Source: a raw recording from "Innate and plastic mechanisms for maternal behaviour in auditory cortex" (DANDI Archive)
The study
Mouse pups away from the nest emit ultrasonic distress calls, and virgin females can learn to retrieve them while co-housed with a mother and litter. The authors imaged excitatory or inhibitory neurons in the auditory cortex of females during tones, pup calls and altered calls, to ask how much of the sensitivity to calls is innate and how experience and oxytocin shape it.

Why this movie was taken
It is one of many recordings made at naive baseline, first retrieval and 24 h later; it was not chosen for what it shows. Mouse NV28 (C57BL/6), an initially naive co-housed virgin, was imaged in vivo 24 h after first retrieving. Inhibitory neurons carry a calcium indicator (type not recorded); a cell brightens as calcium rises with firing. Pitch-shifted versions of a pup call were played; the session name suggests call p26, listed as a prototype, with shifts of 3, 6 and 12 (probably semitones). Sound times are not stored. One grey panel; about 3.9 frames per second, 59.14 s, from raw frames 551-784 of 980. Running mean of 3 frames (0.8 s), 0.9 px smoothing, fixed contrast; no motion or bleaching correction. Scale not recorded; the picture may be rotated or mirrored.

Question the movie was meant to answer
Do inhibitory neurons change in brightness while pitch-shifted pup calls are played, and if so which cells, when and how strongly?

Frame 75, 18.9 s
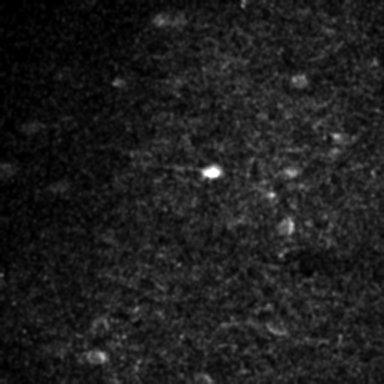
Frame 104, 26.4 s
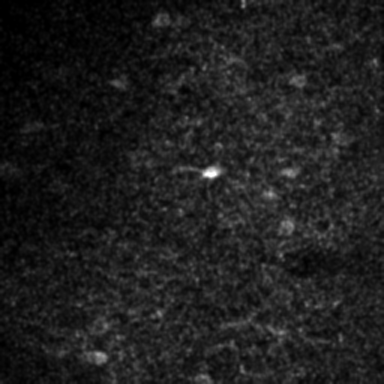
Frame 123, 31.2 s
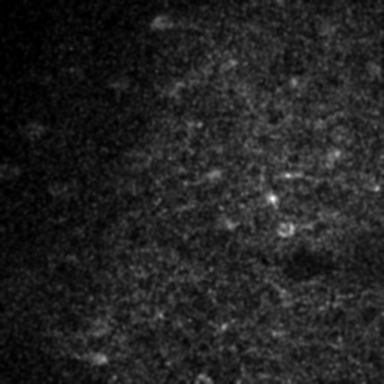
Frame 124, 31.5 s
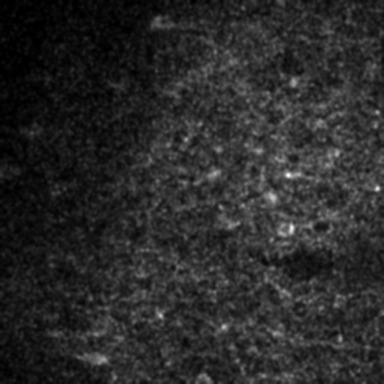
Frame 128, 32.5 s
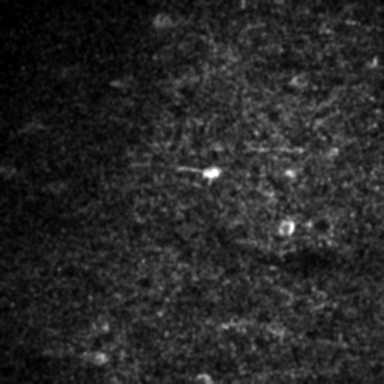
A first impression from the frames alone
The same few neurites light up at 13.3 s and again, more strongly, at 44.3 s. Seen: the neurites of the small 13.3 s event sit where the large 43.8-44.3 s event later appears. They are the streak beside the touching pair, the bright point below the central-to-pair body and the compact spot beside the dark oval. Weak structures occupy some of these places in quieter frames (the spot near 35-38 s, the point near 40.5 s), so the neurites were probably already in the slice and then brightened. This favours calcium entry over a new section. The events are about 31 s apart, close to the 30.7 s pattern in the sister recordings, and the sheets show no comparably strong recruitment of this set between them. Inference: a fixed set of processes, possibly one cell's arbor, may respond to one particular sound in a repeating order. One repeat in 59 s could be chance, and a weaker version of part of the set near 4.9 s does not fit that interval.

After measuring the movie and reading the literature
Same inhibitory-cell branches flash together in two recordings
In one mouse's hearing cortex the same set of thin inhibitory-cell branches lit up together as one strong flash in each of two recordings, with several weaker and partial repeats; a link to one particular sound was suggested by the timing but was not established.

Tests that could not be run come first: the stimulus log and the full 980 frames were unavailable, so no sound response has been demonstrated. A test that could be run went against the first reader: with regions taken from another recording, the 13.6 s event (3 of 10) is no stronger than events at 4.6 and 20.0 s (4 of 10 each).

What remains is simpler. Inhibitory cells send thin branches through the plane, often from a body elsewhere. At 44.3 s a whole set of these brightens: 18 of 18 regions. In a second recording of the same field the same set brightens at 5.1 s: 17 of 18, pattern match r=0.58 against a displaced-template maximum of 0.13. Partial recurrences come at irregular times in both. At 13.6 s, 9 of 18 regions rise, and the match of 0.26 exceeds all 264 displaced controls. So recurrence of the same branches is seen, in two recordings of one field in one mouse, and is claimed no wider.

Calcium entry is the natural cause but is inferred. Cell bodies stay in focus at 13.6 and 44.3 s, though not at the sister's 5.1 s. No parent body was found. Whether this is one arbor or several is open, because weak events recruit different subsets.

The timing deserves a fair statement. Three sister recordings of pitch-shifted calls, from three mice, show brightening every 40 frames at one shared phase, cycling in threes. On that timetable, six sounds fall in this movie. The branches light at both repeats of one slot (9 and 18 of 18) and at none of the other four (at most 1 of 18). That is 2 of 2 versus 0 of 4, p=0.067. Against it stand the off-timetable events, the absence of a significant lock in this movie's own global signal (p=0.14), the broad brightening at 44.3 s, which suggests arousal, and the second recording, whose large events miss the timetable, if it applied there.

Could processing have made it? The 3-frame running mean stretches and can merge brief events but cannot create a repeated spatial pattern. Missing motion correction was repaired in-plane; depth was only checked indirectly. Saturation clips the peak slightly. The 59 s excerpt is the real limit: it holds only two repeats of each sound, and drawing regions on 44.3 s favours that event.

Whole-branch interneuron events are known in hippocampus (PMC6428725), and sound responses in auditory-cortex interneurons are known (PMC6226614). The source paper could not be opened. This is a modest new case of a known kind.

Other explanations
1. Spontaneous or arousal-linked firing of the arbor (about 45%, near-equal with the sound link). For: events off the timetable at 2.3, 4.6, 20.0 s and in the sister; distant neuropil up 18-32% at 44.3 s; r=0.48 with global brightness. Against: the largest event, and the 13.6 s one, fall on the same predicted slot with rise at raw mod 40 = 1.7 and 2.8, beside 2.2-3.6 in the sisters. Movement and pupil were not recorded, so untested.
2. Several independent neurites rather than one arbor (about 40% for the weak events). For: 31.7 s engages (377,187), (313,176), (290,174) but not (302,186); 4.6 s engages others; low mutual correlation. Against: 18/18 and 17/18 together at the two strong events. Tracing in depth would decide; not possible here.
3. Depth movement exposing another section (about 8% for 13.6 and 44.3 s; about 25% as contributor at the sister's 5.1 s). For: low focus scores at the sister's 0.3 and 5.1 s and at main 31.7 s. Against: normal focus at main 13.6, 20.0, 44.3 s and sister 15.6, 38.1, 48.6 s.
4. Processing artefact (under 3%): see the full report.

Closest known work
Nearest opened: PMC6428725 (passages), two-photon calcium imaging of dendrites of hippocampal CA1 interneurons in awake mice. Same: calcium rises that spread through whole recorded branches, and local ones, varying from event to event. Differs: hippocampus, traced dendrites with known somas, locomotion not sound. Left as new: only that a comparable event recurs in the same branches of auditory-cortex inhibitory cells across two recordings; a new place for a known kind of event.
PMC6226614 (passages): NDNF layer-1 interneurons and SST axons in auditory cortex answer sounds; differs in that no recurring whole-arbor event was described in the passages read. 
PMC8387235 (passages): pup retrieval and auditory cortex by photometry and single units; no neurites. 
Not opened, search results only: PMC9640570 (dendritic spikes in hippocampal PV cells), PMC4460767 (VIP cells in auditory cortex), PMC6664352 (review of calcium signals in dendrites and axons).

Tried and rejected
That 13.6 s is a privileged repeat: not upheld with independent regions or templates. The body (290,172) as parent: its rise at 44.3 s in a check vanished once branch pixels were removed; (269,196) likewise. A new section as cause of the main pair: unlikely, focus normal. A 30.7 s repeat of the whole-frame pattern in this movie: not found (0.0015, noise 0.008), although the same measure finds it in three sister pitch movies (0.036-0.039). A 30.7 s repeat in rec_15980834: not found. Its roughly 41-frame spacings (21 to 62, 150 to 191) resemble the 40-frame timetable but disagree in phase (26-27 versus 35-36); undecided. A script stopped part way and its remainder was rerun. Not possible: registering all 980 frames, the stimulus log, behaviour, a depth stack.

